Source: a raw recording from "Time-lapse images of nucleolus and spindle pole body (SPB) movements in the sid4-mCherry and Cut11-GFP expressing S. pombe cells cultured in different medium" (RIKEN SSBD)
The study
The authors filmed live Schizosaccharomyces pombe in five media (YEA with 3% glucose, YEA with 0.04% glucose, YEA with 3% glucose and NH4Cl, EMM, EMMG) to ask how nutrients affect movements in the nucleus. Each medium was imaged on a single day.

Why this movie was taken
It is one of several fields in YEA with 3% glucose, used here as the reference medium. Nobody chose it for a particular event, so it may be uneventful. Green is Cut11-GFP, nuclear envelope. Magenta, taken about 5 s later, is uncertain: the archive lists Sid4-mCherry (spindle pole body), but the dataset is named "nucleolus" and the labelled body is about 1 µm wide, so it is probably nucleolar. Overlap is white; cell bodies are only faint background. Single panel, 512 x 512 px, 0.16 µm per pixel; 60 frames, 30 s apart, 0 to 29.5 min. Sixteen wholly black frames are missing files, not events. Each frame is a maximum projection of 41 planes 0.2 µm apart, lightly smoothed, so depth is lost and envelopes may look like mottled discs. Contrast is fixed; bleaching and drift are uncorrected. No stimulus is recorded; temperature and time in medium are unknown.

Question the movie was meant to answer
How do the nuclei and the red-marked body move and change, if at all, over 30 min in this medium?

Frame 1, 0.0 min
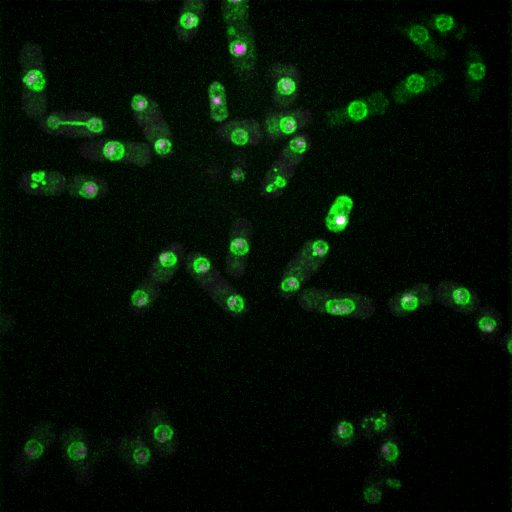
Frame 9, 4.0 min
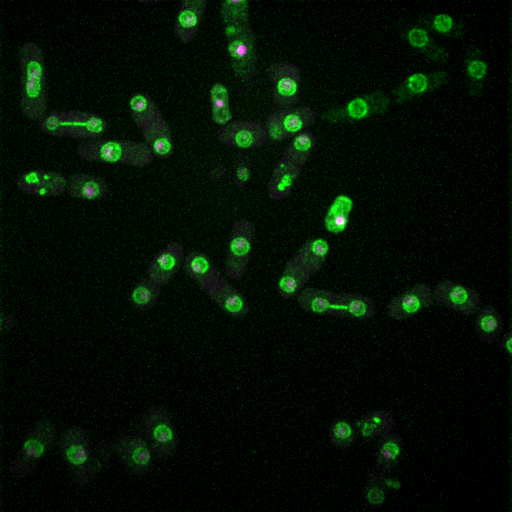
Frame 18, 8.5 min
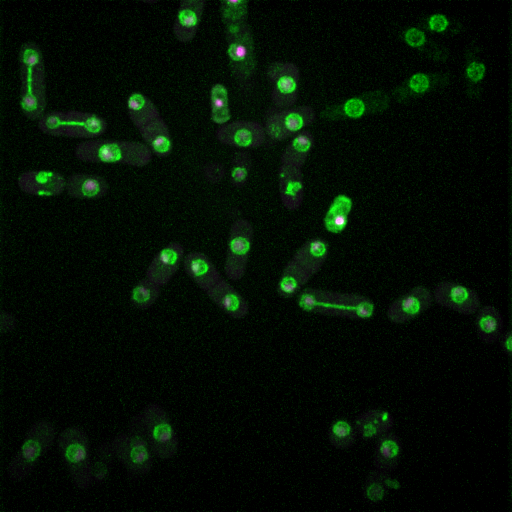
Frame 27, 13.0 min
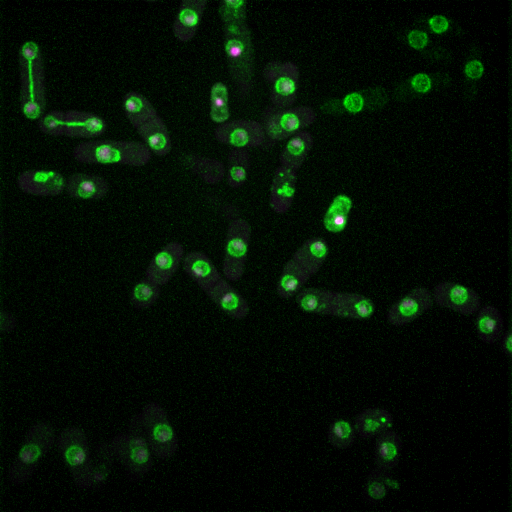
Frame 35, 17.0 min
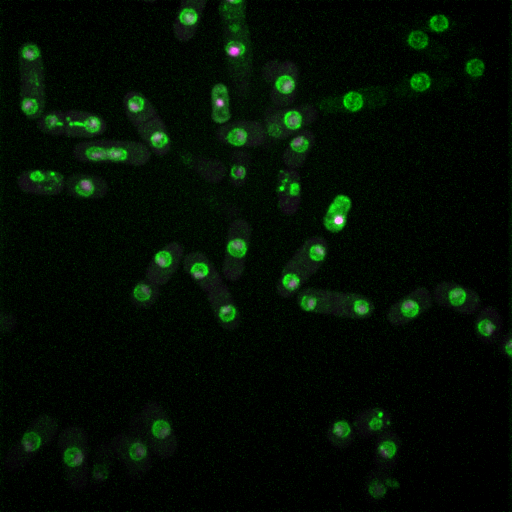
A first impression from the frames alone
A nuclear bridge that outlasts its normal lifetime breaks off-centre where the septum appears. Frames: the Cut11 bridge is present from 0 to about 16.5 min, while the other three complete bridges last roughly 6.5 to 10 min. The daughters stay 6-7 µm apart instead of reaching about 9 µm. The bridge thins and breaks about 2 µm from the smaller daughter, where a line poor in cytoplasm sharpens over the same minutes. Established: the bridge normally opens by local envelope disassembly at its middle. Inference: the normal opening failed or was late, and the closing septum squeezed or cut the bridge. That would be a cut-like backup route which still leaves two closed, round nuclei. A displaced bridge midzone that happens to coincide with the septum is the main alternative.

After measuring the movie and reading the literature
A long-lived nuclear bridge parts at the septum
In one short, unevenly dividing fission yeast cell the bridge between the two new nuclei was still whole while the dividing wall seemed to form across it, and then parted at the wall, whereas in the five comparison cells that could be measured the bridge parted first; whether the wall cut it was not tested.

What cannot be tested comes first: without spindle, ring, wall or DNA markers, nothing here shows what broke this bridge.

A dividing fission yeast nucleus ends as two balls joined by a thin bridge. Normally pores are dismantled at its middle, the envelope opens there and the spindle disassembles (PMC11148042; PMC8129912). The septum starts as slow ingrowth in anaphase B and closes later (PMC5993333).

The short upper-left cell departs from this. It is 10.7 um long with compartments of about 4.2 and 6.6 um and nuclei of 3.8 and 6.4 um2 in projection. Its bridge is extended at frame 1, whole to 11.5 min, thinner at 13 and parted by 17-18.5 min. Same-field bridges last 6.5-10 min, but E2, H2, I2 and L4 in other movies reach 10-12 min or so, E2 left-censored. It is therefore the longest seen, not far apart. Its nucleoli stay 6.3-6.9 um apart; three others reach about 9 um.

The red cytoplasm gives an independent septum view. A line is seen in early averages; on-axis it is near null in frames 1-8, then 0.13 by 4-5.5 min and 0.20 by 6-7.5 min (null 0.04-0.07, final 0.19-0.30). The bridge parts within about 0.2 um of it, 1.3 um from the bridge midpoint.

By number, the on-axis line precedes the break in 1 of 6 cells. The other five break first: A frames 29-31, line 37-41; C 20, line about 33; F2 9-12, line 13-17; H2 37-40, line 45; G2 within 1-5, line 5-13, with poor position lock. Weak edge dips (0.09-0.15) precede or accompany the break in A, C, G2 and H2, as known anaphase ingression predicts, mostly not above their nulls.

Several results oppose cutting. The bridge survived 6-9 min of on-axis line. Thinning was gradual, with beads, a second gap and debris like normal cells. In C, also off-centre, the first gaps already lie near the future septum before it shows, so coincidence does not require a cut.

Maximum projection, light smoothing and 4-frame averaging can hide a small opening in the septum or superpose bridge and wall lying at different depths; they could make an incomplete septum look closed. They were the same for all cells and would not by themselves reverse the order in one, though B's brighter cytoplasm may aid detection. Missing frames limit break times to 0.5-1.5 min.

So the observation is confirmed in one cell, with 'line sharpens during thinning' corrected to mostly before. The interpretation is partly supported: late opening relative to septation, yes; cutting, untested. Overlap of septation with anaphase, delayed midregion opening and cut septa are published; a bridge parting at an off-centre septum with two round nuclei was not found in limited searches or the record.

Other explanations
1. Normal local envelope opening, only late, lying near the division plane (about 35%). For: beading, debris, gradual thinning, cell C as above; in A too the gap (4.3-4.5 um) is within 0.3 um of the later septum (4.6 um), so co-location alone is weak evidence. Against: in B the middle of the bridge stays bright.
2. Septum or division-site signals trigger local dismantling rather than cutting (about 15%). Fits the delay; untestable here.
3. Early septation in a short cell rather than a late bridge; compatible with any of the above. Septum ingression in anaphase B is normal and earlier in short cells (PMC5993333). It explains overlap, less well the >=11.5 min whole bridge and flat length.
4. The line is not a septum, or is an incomplete septum with the bridge passing through its opening (not a septum about 5%; incomplete at the time: likely and not excluded). The line persists to the end with the depth of later septa in A and C.
5. Sick or light-damaged cell (5-10%, not exclusive): unequal nuclei and nucleolar signal, dying cells in the field.

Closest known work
Nearest: PMC5993333 (opened). Wild-type septum and furrow ingress from early anaphase B, 5.7 min after its onset, spindle disassembly 7.1 min later (28 C); timing scales with size; authors raise timing adjustment to avoid breaking a persistent spindle. Same: septum overlaps an intact anaphase bridge. Differs: on-axis closure follows spindle disassembly; no bridge parting at a septum in the passages read.
PMC11148042 (opened): local envelope breakdown in the anaphase midregion, delayed in taz1 mutants in the cold; unremoved pores cause failed karyokinesis. Same: late opening. Differs: mutant or cold, no septum-sited parting in passages read.
PMC8129912 (opened, a check, review): the normal route, pores dismantled at bridge centre.
PMC7814194 (opened): arrested mutants; ring and septum intersect unseparated chromosomes (cut). Differs: no separated daughters.
PMC2953530 (opened): division without spindle microtubules, and cut septation.
PMC4957831 and PMC6037054 (abstracts only): budding yeast premature spindle breakage; media effects on cut in lipid mutants.
Left as new: one cell in which a long-lived bridge parts at an off-centre septum and leaves two round nuclei.

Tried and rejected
Green tracking failed because the bridge drew the tracker; replaced by red nucleolar tracking. Crop boxes for A, C, D wrong in a check, fixed in a check. A check's automatic septum search locked on the nucleolus edge; its kymographs, lengths and green values were used, not its dips. In a check the search failed for I2, L4 and E2 (1.0-1.5 um) and late in G2; the first three are not in the count. K4 (oblique septum) and N4 (poor track) left out; D shows no line by the end, so it is right-censored. First EMM/EMMG run failed, repeated. Not run, call budget spent: break position against septum in all off-centre cells, a shuffled-position test of B's coincidence, tracking of bridges in field11 and EMMG. My first version overstated three things, now corrected: whole for 13 min (11.5), 7 min or more of closed-looking line (6-9), and lifetime contrast (E2, H2, I2, L4 omitted).

